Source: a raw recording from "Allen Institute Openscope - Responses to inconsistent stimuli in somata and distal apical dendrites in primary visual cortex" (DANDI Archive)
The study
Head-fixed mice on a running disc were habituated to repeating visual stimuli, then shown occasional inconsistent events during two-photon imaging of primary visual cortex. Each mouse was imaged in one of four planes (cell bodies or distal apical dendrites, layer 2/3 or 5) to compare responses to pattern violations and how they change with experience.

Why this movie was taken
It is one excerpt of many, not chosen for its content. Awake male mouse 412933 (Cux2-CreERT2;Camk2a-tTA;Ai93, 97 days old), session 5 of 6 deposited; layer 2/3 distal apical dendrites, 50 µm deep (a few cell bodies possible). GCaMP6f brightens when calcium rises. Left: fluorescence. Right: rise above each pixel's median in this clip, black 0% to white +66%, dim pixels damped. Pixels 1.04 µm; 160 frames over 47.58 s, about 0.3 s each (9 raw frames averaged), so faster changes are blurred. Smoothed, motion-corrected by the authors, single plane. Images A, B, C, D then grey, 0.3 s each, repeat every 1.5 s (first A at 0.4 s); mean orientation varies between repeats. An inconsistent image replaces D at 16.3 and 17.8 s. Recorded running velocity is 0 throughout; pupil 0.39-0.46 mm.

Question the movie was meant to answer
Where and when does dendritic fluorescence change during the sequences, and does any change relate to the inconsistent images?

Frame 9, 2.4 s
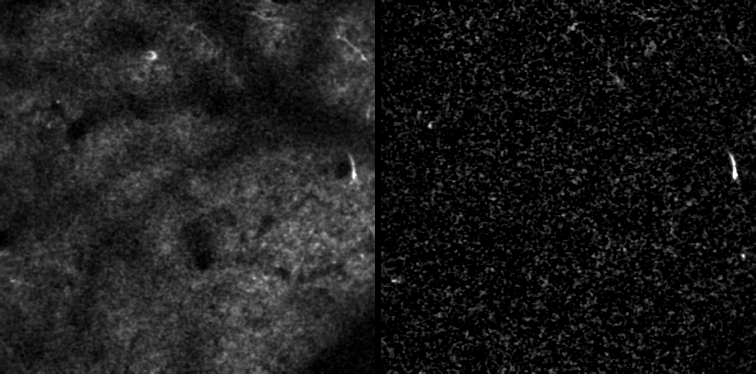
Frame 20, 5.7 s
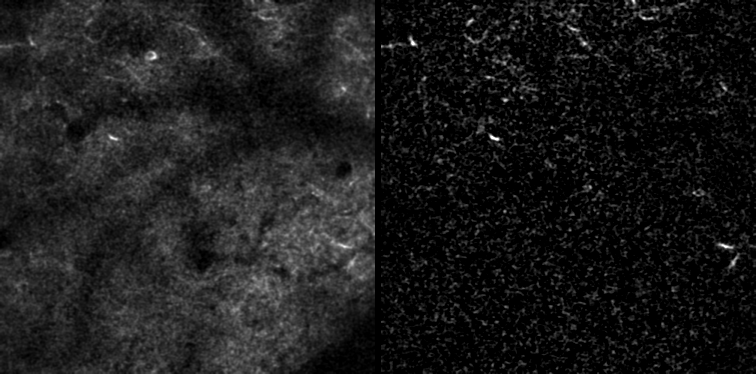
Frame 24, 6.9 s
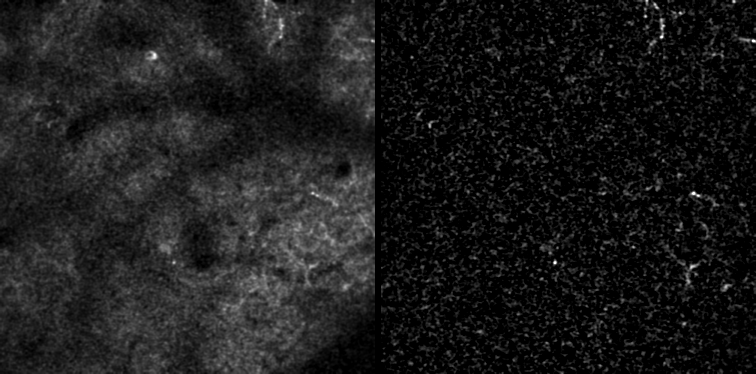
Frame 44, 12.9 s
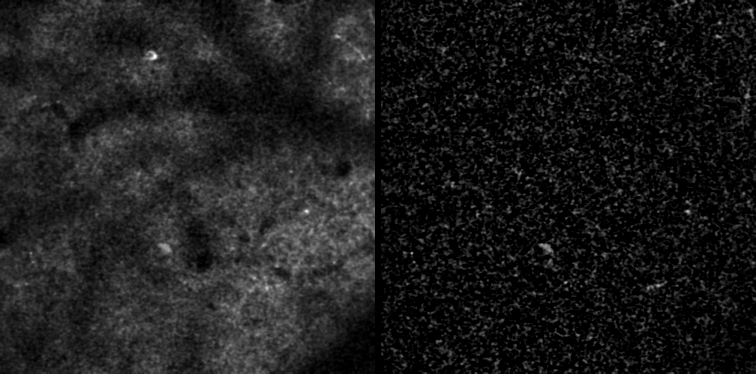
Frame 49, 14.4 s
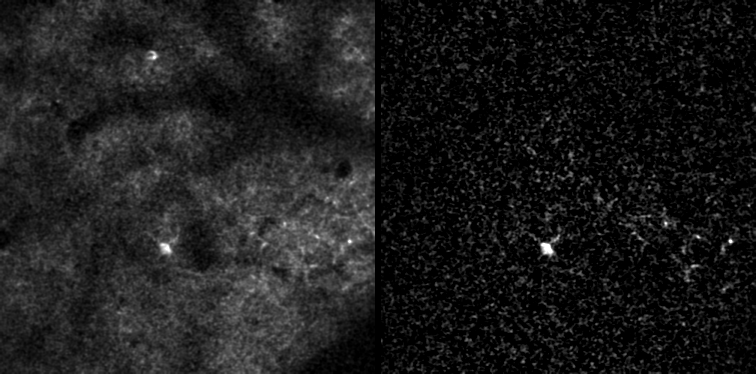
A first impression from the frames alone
A spot fires alone early in the clip, is missing from one strong group burst and joins the other. The isolated spot at 1.2 s (on from 0.3 to about 1.5 s by the notes) matches in position the spot at the tip of the upright process at 41.6 s. There it fires with the whole local group and a faint remnant remains at 41.9-42.2 s. In the equally strong burst at 20.3 s, with the same process and neighbours bright, the spot is not evident. A small structure near this place also brightens at 40.1 s, one cycle before the 41.6 s burst. If the spot is a spine or distal stretch of the same dendrite, it shows an independent synaptic or local event, plus variable invasion when the rest of the branch fires. Failure of back-propagating spikes in some branches is known from slices. Seeing one site both independent and conditionally coupled in an awake animal would be informative.

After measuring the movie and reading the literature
Lone calcium spot probably belongs to another fibre
A small calcium spot stays dark in five of six bursts of a nearby group of nerve-cell processes and shares only one, an overlap that chance gives in about 30-45% of shuffles, so it most likely belongs to a different fibre, though its connection could not be traced.

What decides this finding, tracing the spot to its parent fibre, could not be done: there is no depth stack and no full-rate record. What follows concerns one spot in one clip.

The observation is real. A compact spot in layer 1 of visual cortex brightens at 0.3-1.5 s while the upright process nearby, whose lit part starts about 13 µm away, is flat. It is missing when that process and its neighbours burst at 20.0-20.3 s, and bright when they burst at 41.6 s. The two bursts are equally strong in the process, yet the spot gives -5 and 83 grey levels against noise of 9.5. Motion is negligible in the frames tested, and averaging raw frames could not produce this.

The interpretation does not follow, because nothing ties the spot to that process except position and one joint event. The process and three blobs act as one unit, plausibly one neuron (r 0.81-0.88). The unit has six events; the spot is silent in five and fires alone again at 10.2 s. Four of the five misses are weak group events in which little might be expected. Shifting the traces gives at least one such coincidence in 28-45% of cases. The overall correlation is reached in only 6.9% of shifts, so weak coupling is not ruled out.

There is a hint of where the spot belongs. While it is bright in frames 2-4, a faint line leads to the left, away from the process. With that direction fixed, the line is raised again around the joint event: no other window of 137 is as high, and it holds in the two frames when the group is quiet. Against this, the line is not seen at 10.2 s or in frames 5-6, and the support is a single later event. The structure at 40.1 s is a third, oblique one about 5 px away.

The most likely account is two neurites lying close together that once fired together. Axonal bead or thin dendrite cannot be told apart. The weak rise one frame before the joint burst (z 3.5) is too slight to build on.

Compact lone transients were found in four of five other movies, about ten of nineteen round by eye, so such spots are ordinary here. The source papers, in the passages read, do not treat this. The nearest work opened, PMC6821494, already reports single-spine activity in awake mice with traced parents, and PMC8979587 branch-specific failure of spike-evoked calcium in layer 2/3 cells. Nothing is established here beyond them.

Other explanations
1. Spine or distal stretch of the same dendrite with its own synaptic events and variable invasion (about 10%). For: nearly in line with the process tip, joint at 41.6 s with similar level at 41.9 s. Against: 5 of 6 group events missed; predicted 47-50 grey levels at frame 69 by scaling from 140, observed -5 (SD 9.5); faint line points elsewhere; gap dark in the joint burst (z 1.1, 0.7), which a link out of plane would also give. About 4-5 by 3 µm is large for one spine head (a check and established knowledge). 
2. Within the favoured explanation, presynaptic bead on a GCaMP-positive axon (about 35%) or a stretch of thin dendrite or dendrite crossing the plane (about 45%). For the axon: compact, with faint co-active dots. Against: dots near noise. Nothing here separates the two; the split is a judgement. 
3. Another branch of the same cell as the group (about 5%). Against: r 0.19 against 0.81-0.88 within the group. 
4. Motion, focus or noise artefact (below 2%). Against: shifts at most 0.15 px in tested frames, neighbours bright when the spot is missing. 
5. Spot temporarily unresponsive at 20.3 s (below 3%). Against: its last clear event was at 10.2 s and it was at baseline.

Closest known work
Nearest: PMC6821494 (opened by passages): awake mouse motor cortex, soma and up to 300 µm of dendrite with spines resolved. Reports activity restricted to single spines, most dendritic events global, and almost no independent activity in layer 2/3 dendrites. Same: isolated micrometre-scale event in an awake mouse. Different: there the spine's parent was traced. Left as new here: nothing established, only an untraced single example. 
PMC8979587 (opened by passages): layer 2/3 pyramidal cells, back-propagating spikes fail to evoke calcium influx in specific branches, with influx highly correlated between nearby spines and with their parent shaft. Different: electrical recordings and identified branches. It makes all-or-none failure at one spine beside a bright shaft less likely. 
PMC6974354 (abstract only): V1 layer 5 tufts in awake mice, widespread highly correlated events. 
PMC6664352 (abstract only): review warning that calcium signals are hard to interpret when only one compartment is seen.

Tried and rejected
Bridge between spot and process: at baseline in both strong bursts, lit only at 40.1-40.4 s with a different oblique structure. Proportional prediction: at frames 68-69 predicted 28-50, observed -8 and -5; at weaker events the process predicts only 9-13, about one noise SD, so those misses are weak evidence, though blob B predicts 25-38. Coincidence as evidence of coupling: not distinguishable from chance. The first line-window test gave 2.5% but included overlapping windows; replaced by the held-out test. Full-rate traces and a depth stack were not available.

